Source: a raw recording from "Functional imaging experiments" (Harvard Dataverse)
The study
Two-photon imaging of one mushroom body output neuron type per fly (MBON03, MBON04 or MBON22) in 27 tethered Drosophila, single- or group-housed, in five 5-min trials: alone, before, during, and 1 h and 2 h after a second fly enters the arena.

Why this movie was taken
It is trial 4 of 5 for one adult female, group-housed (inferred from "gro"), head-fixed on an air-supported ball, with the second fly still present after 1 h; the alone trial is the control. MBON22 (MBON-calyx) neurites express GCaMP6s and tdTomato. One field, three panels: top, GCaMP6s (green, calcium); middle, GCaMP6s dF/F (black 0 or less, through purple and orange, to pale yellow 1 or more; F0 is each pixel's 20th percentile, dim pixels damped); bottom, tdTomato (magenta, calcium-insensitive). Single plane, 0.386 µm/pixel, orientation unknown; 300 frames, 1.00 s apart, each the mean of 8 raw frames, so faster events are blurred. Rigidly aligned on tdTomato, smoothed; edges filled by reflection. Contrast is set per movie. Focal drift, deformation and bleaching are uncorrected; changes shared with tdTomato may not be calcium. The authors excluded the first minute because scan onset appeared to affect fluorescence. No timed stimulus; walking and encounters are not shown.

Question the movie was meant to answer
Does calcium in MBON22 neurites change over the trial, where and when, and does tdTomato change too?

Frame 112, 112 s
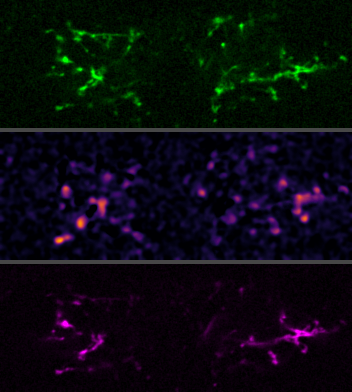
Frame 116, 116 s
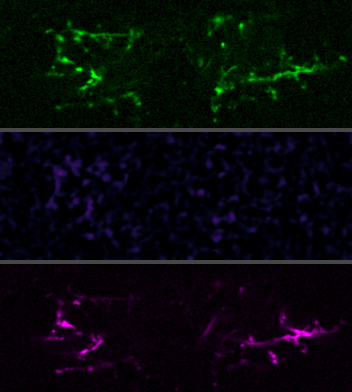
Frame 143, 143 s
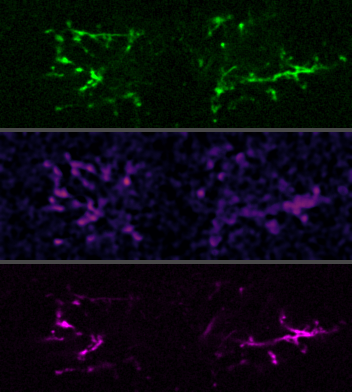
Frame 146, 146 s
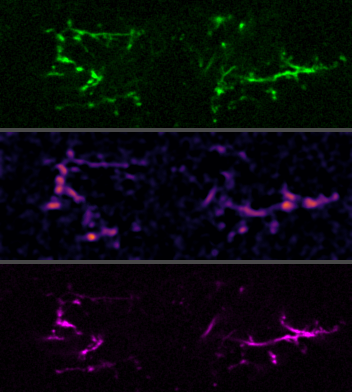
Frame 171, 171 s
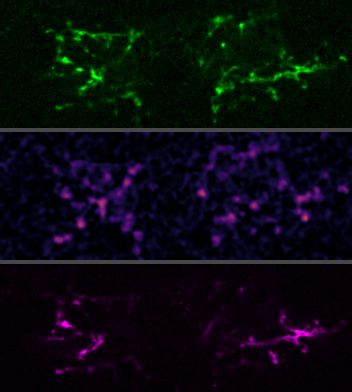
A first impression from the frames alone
Brain displacement often coincides with the end of a calcium bout. Seen (frames and notes): the scattered-spot depth pattern appears within about a second of raised thick-branch calcium at 111 to 112, 170 to 171, 219 to 220 and 299 to 300 s. A looser case is the bout ending at 252 s before the 258 s mosaic. The opposite upright-and-oblique pattern often falls inside or at the start of bouts (104, 146, 211, 246 to 248 s). The notes used movement mainly to explain away dF/F and did not ask whether movement and calcium are timed to each other. Inference: one behavioural or motor state, such as starting or stopping walking, grooming or proboscis extension, could both drive MBON22 and move the brain. Counter-evidence: scattered patterns at 121, 132 and 292 s follow no strong bout, upright-and-oblique patterns at 137, 196 and 266 s carry little calcium, and a depth shift can itself cut the thick-branch signal and so seem to end a bout.

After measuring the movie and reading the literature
Brain shifts dim branches; calcium link unsettled
In one fly, brain shifts dim the imaged nerve branches in both the calcium and the inert red channel, which explains much of what looks like calcium bouts breaking off, yet the steepest corrected calcium falls still sit near such shifts more often than chance by some measures, so a real link is neither shown nor excluded.

MBON22 collects input in the mushroom body calyx. Do its spontaneous calcium bouts end when the brain moves, as they might if one behavioural state drove both? The decisive tests, behaviour alignment and other flies, cannot be run here. Cause is therefore untested; everything below concerns one fly.

Much of the visible effect is optical. At all 11 entries into the scattered-spot pattern in this trial, the thick branch loses calcium-insensitive tdTomato; GCaMP falls in 9, and exceeds the tdTomato loss in only 4. The depth index predicts branch tdTomato at r=-0.94 and the G/T ratio at -0.02. Raw GCaMP dims with displacement in all five trials. The dF/F panel, with its pixelwise baseline, turns this into a bout that seems to shatter into spots.

Calcium bouts are nevertheless real: corrected signals from left and right arbor, matched with disjoint reference frames, agree at r=0.87. Of the four close cases, corrected calcium falls in two (112-116, 218-223), stays high in one (171), and one ends the movie (299). The cleanest fall, at 252, has no displacement.

The statistics disagree with one another. Starting from displacements, corrected calcium before and after 69 episodes hardly differs (gain -0.8%, p=0.18; G/T and regression residuals null); in this trial 4 of 11 episodes are followed by a fall above 5%. Sharp termination within a second as a rule is thus unlikely. Starting from the steepest corrected falls, however, 12 of 18 across five trials lie near a spot state (chance 5.3, p<0.0005), 4 of 6 in this trial, whereas rises are not enriched (5 of 21). This held at p<0.05 in 6 of 9 matching settings, and never when tdTomato was put through the same pipeline. It vanished with full regression on tdTomato shape and brightness (7 of 21, chance 6.5) and weakened at lower thresholds. The falls come late in or after the spot state, which could be biology or imperfect matching. This result went against my first reading, and I have withdrawn the claim that only chance remains.

A slower asymmetry, calcium higher 5-9 s before displacement than after, appears in 1 h and alone only, and its window was chosen after looking. One-second averaging prevents finer ordering.

That axial motion can mimic activity is known (PMC7318612), as is walking-linked brain activity (PMC10168698; PMC6395010). What would be new is the clustering of steep MBON22 falls near displacement. I put a real association at about 35% and a shared behavioural cause at 25%. The source paper was not found.

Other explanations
(1) Shared motor or behavioural state drives MBON22 and moves the brain, about 25% (most of the 35% above). For: 12 of 18 steep falls, rises 5 of 21; weak higher-before-than-after calcium at 5-9 s in 1 h and alone. Against: null residuals and episode means; no behaviour seen; before shows no 5-9 s effect, during and 2 h not significant.
(2) Displacement regularly ends bouts within about 1 s, under 5%. Against: 4 of 11 episodes in 1 h fall >5%, 171 keeps its calcium, 252 falls without displacement, +/-1-3 s asymmetry null.
(3) Imperfect depth matching makes gain fall around rare states, about 40%. For: gain falls late in or as the spot state leaves, residual regression abolishes it, and the tdTomato control still correlates with depth (-0.10 to -0.59). Against: tdTomato falls are not significantly enriched; null simulation 0 of 60, though it produced more falls per run (27) than the data.
(4) Chance after multiple tests, about 25%.
(5) All dF/F is focus, under 5%: left-right r=0.87 with disjoint references and the fall at 252.

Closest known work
Nearest: PMC7318612 (opened, passages), mouse cortex two-photon: axial shifts change bouton brightness, and correcting them substantially alters apparent activity-running correlations. Same: displacement can pass for activity. Differs: species, and a reference volume corrects z. Left as new: only the unsettled clustering of steep MBON22 calcium falls near displacements in one fly.
PMC12214772 (opened, passages): fly larva, brain motion confounds GCaMP, red ratio used; volumetric tracking.
PMC9605690 (opened, passages): tethered adult flies, GCaMP6s and tdTomato, translation and deformation corrected from red; walking encoded by most descending axons.
PMC10168698 (opened, passages) and PMC6395010 (opened, passages): brain activity rises with walking, little with grooming; movement artefacts separated. They make a shared behavioural cause plausible; no MBON22 or bout-end timing in the passages read.
PMC10225628 (abstract only): larval calyx MBON-a1/a2; different stage and question.

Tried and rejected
Raw-GCaMP cross-correlation with depth (r=-0.36, lag 0): not calcium evidence, tdTomato shows it more strongly. G/T: carries a ratio offset, r 0.30-0.51 with the spot state in before, during and 2 h, so G/T falls as spots leave (19 of 33) are expected without calcium. Displacement speed against gain in 1 h (r=-0.24): likely poor matching of moving averages. The 5-9 s lag asymmetry: post hoc; pooled gain p=0.003 at 20-s high-pass, p=0.44 without 1 h and alone. My own first conclusion, that close coincidence is artefact plus chance with under 5% for a link, is withdrawn after checks. In single trials, before shows high-then-fall at 38% of peaks (chance 14%, p=0.005, uncorrected) and during shows falls at 50% of onsets (p=0.005, uncorrected), in gain but not in G/T; 2 h shows neither.
Processing: 8-frame averaging blurs order within 1 s, so "within a second" cannot be ordered; rigid alignment leaves deformation in; display gamma and clipping were inverted or excluded without changing the sign of either channel's relation to depth; the dF/F panel's pixelwise F0 turns displacement into bright spots and was not used for measurement.

